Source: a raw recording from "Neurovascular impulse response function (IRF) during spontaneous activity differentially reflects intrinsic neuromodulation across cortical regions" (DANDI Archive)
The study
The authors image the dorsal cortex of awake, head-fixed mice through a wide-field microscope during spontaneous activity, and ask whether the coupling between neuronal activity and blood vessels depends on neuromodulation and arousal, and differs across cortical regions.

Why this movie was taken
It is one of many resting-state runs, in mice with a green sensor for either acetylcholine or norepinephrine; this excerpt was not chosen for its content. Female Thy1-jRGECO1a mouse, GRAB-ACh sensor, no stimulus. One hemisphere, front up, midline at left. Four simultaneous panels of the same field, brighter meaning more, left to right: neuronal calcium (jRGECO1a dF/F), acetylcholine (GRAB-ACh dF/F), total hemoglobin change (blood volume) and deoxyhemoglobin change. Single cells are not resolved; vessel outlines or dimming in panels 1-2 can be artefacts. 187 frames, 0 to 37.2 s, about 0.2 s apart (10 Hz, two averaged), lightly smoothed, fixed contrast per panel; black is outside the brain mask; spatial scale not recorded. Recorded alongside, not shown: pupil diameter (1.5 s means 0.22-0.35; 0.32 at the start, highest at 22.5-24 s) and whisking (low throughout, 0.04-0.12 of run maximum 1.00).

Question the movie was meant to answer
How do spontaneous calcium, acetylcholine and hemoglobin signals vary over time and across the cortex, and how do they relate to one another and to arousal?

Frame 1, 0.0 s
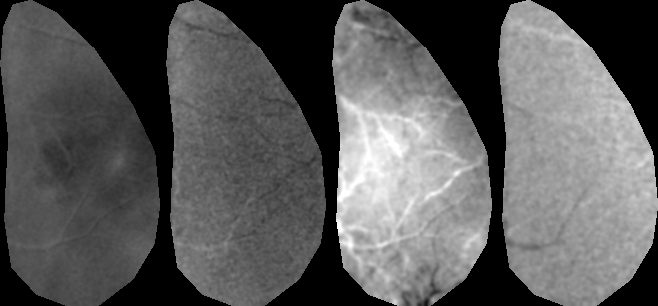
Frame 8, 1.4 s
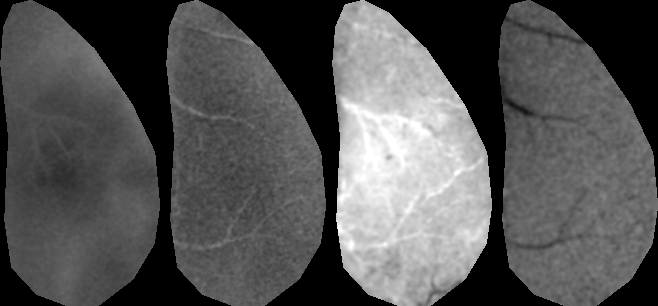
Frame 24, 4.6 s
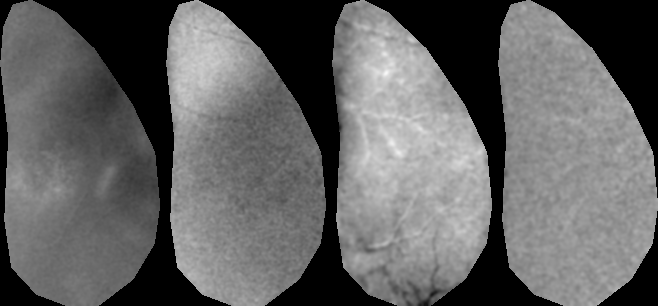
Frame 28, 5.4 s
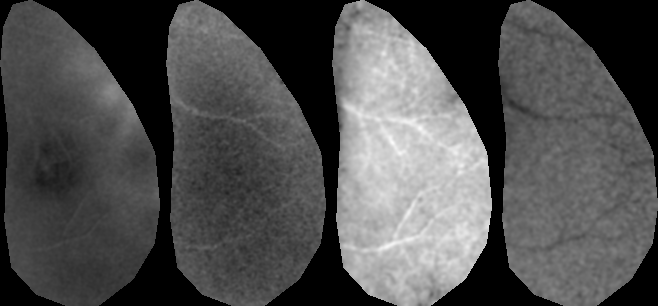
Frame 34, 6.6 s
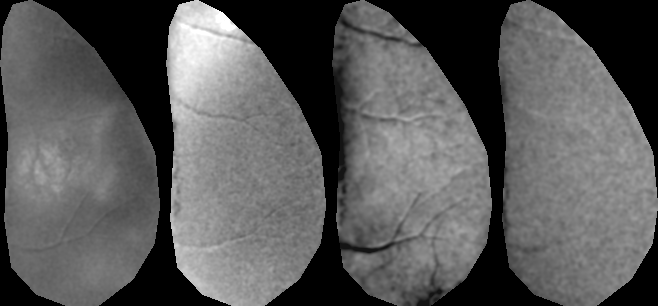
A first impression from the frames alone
Two alternating cortical states: medial firing with high acetylcholine, and frontal/lateral firing with low acetylcholine. Seen: the medial patch is active with frontal acetylcholine surges (4.6, 6.6, 11.2, 21.2, 34.0 s). It is among the darkest tissue when acetylcholine is low and frontal or lateral cortex fires (26.4, 29.6, 32.8, 37.2 s). Local firing does not predict frontal release, because frontal neurons fire during acetylcholine troughs. Inference: cortex may switch within a fraction of a second between a body-related cholinergic state and a network with low release. Cholinergic reafference from movement is an alternative.

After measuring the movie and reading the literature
Low acetylcholine: side cortex fluctuates more
In resting mice a midline patch of cortex rises and falls with acetylcholine (6 of 6 movies), but side cortex does not switch to an opposite state (0 of 6); instead, in 5 of 6 movies from 3 mice, its activity swings about twice as much when acetylcholine is low.

The first reader saw two alternating states: a medial patch active with frontal acetylcholine, and frontal/lateral cortex active when acetylcholine is low. The first half stands in 6 of 6 movies; the alternation stands in 0 of 6. The decisive tests of cause (body movement, full runs, cholinergic silencing) cannot be run here.

The medial patch, placed like hindlimb or trunk cortex (inferred), follows frontal acetylcholine: r = 0.78 here and 0.78-0.91 in five other movies. Frontal acetylcholine follows whisking (r 0.68-0.82, five movies).

The opposite state fails. Medial and frontal or lateral calcium correlate positively in 6 of 6 movies. Opposite combinations fill 47% of frames, no more than chance; injecting a real opposed state of 1 SD raises this to 61%, so the test could have seen one. Only one of the reader's four frontal/lateral frames fits fully: at 29.6 s the medial patch is at its 67th percentile, and at 37.2 s frontal and lateral regions are at their minimum.

What low acetylcholine brings is larger fluctuation in lateral cortex: 2.3 times here, 2.1-2.7 times in four of five others, so 5 of 6 movies from three mice. This survives changes of filter, acetylcholine region, split, haemoglobin regression and bout removal. One movie with an inferred sensor identity lacks it. The frontal effect is fragile. Bright lateral frames occur in acetylcholine troughs because swings are bigger there, both up and down.

Against a pure variance account, this clip also has a modest fast negative relation (-0.3 above 0.15 Hz), and at sharp acetylcholine onsets frontal and lateral calcium fall by 0.7 SD. That onset drop appears in 2 of 6 movies only. Splitting by medial calcium works nearly as well in most movies, so acetylcholine is not separated from general state.

Artefacts are unlikely: absorption would move both sensors together, vessel shifts are about 0.1 px and not larger at low acetylcholine, and averaging or smoothing treats both conditions alike. The excerpts were chosen for variable pupil, which favours state effects.

The nearest opened work is a review, PMC6331430: slow fluctuations in quiet wakefulness, suppressed by whisking and cholinergic input in barrel cortex. Phasic acetylcholine with facial twitches is also described (PMC13251989). What is left as new is the simultaneous regional map. The source paper was not available; its archive abstract does not report this.

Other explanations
1. Two mutually exclusive alternating states: about 5%. For: fast negative relation and ACh-onset averages in main and other2. Against: 0/6 raw anticorrelations; opposite combinations at or below chance in 6/6, with a working injected control (at 1 SD the control is clear in main and other2 but masked by shared activity in others, needing 2 SD or more; still only 48% in other4); contrast axis unimodal in 6/6. Mixture models: two components no better than one in main and other5; three best in 5/6, so they give no support for exactly two, but do not show a single state either.
2. Built in by removing shared signal: explains the negative maps after global-signal regression and part of the partial correlations; not the variance ratios or onset dips. About 10% as full account.
3. Haemodynamic, optical or motion artefact: about 5%. Absorption would move both sensors together; medial coupling stays after haemoglobin regression (0.40-0.79); lateral ratio stays in 5/6 (1.91-2.36). Frame-to-frame vessel shift median <=0.14 px and not larger at low ACh, with a 2 px control recovered. The same-lab paper reports that overcorrected crosstalk gives negative correlation, but ACh here is from another region.
4. Movement reafference drives the medial patch, ACh accompanying: compatible with the best explanation, about 50%; untested.

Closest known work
Nearest: PMC6331430 (passages opened), The Cortical States of Wakefulness. Same: large slow fluctuations in quiet wakefulness, suppressed in whisker cortex when cholinergic input rises, and states differing between areas. Left as new: only a simultaneous map of released ACh and calcium showing opposite-sign variance change in medial and lateral cortex. 
PMC13251989 (opened): phasic ACh with brief facial twitches, sustained with whisking; photometry, no regional calcium. 
PMC11177117 (opened): same rig and sensors; no ACh-dependent variance. 
PMC10238096 (opened): shared cholinergic behavioural-state signal over dorsal cortex; axons only. It discusses Lohani et al. 2022 on ACh and cortical activity, which I could not find and which may overlap. 
PMC8253780 (abstract only): interhemispheric correlations in barrel cortex fall during whisking.

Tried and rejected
Two-state reading tested by raw correlation, quadrants with shift null and injected control, bimodality and mixtures: not supported. Global-signal regression gives a negative map, partly by construction. Removing 20-24.4 s: frontal/lateral vs ACh -0.23/-0.24. Robustness of the variance effect over filter, ACh region, split, haemoglobin and bouts: lateral holds in 5/6, frontal is fragile. Onset thresholds 1, 1.5, 2 SD: drop stable in main and other2 only. Lateral peaks at low ACh: p < 0.05 in 3/6 (main, other5, other2), not in other3, other6, other4. Motion and duplicates: not the cause. Data reduction: frame-pair averaging and smoothing act equally in low and high ACh, so cannot create the contrast, but limit timing to 0.2 s; display clipping is <=0.4%; the 37 s excerpts were taken where pupil varies most, which favours state effects and may not represent whole runs. Many comparisons; shift p-values are descriptive.

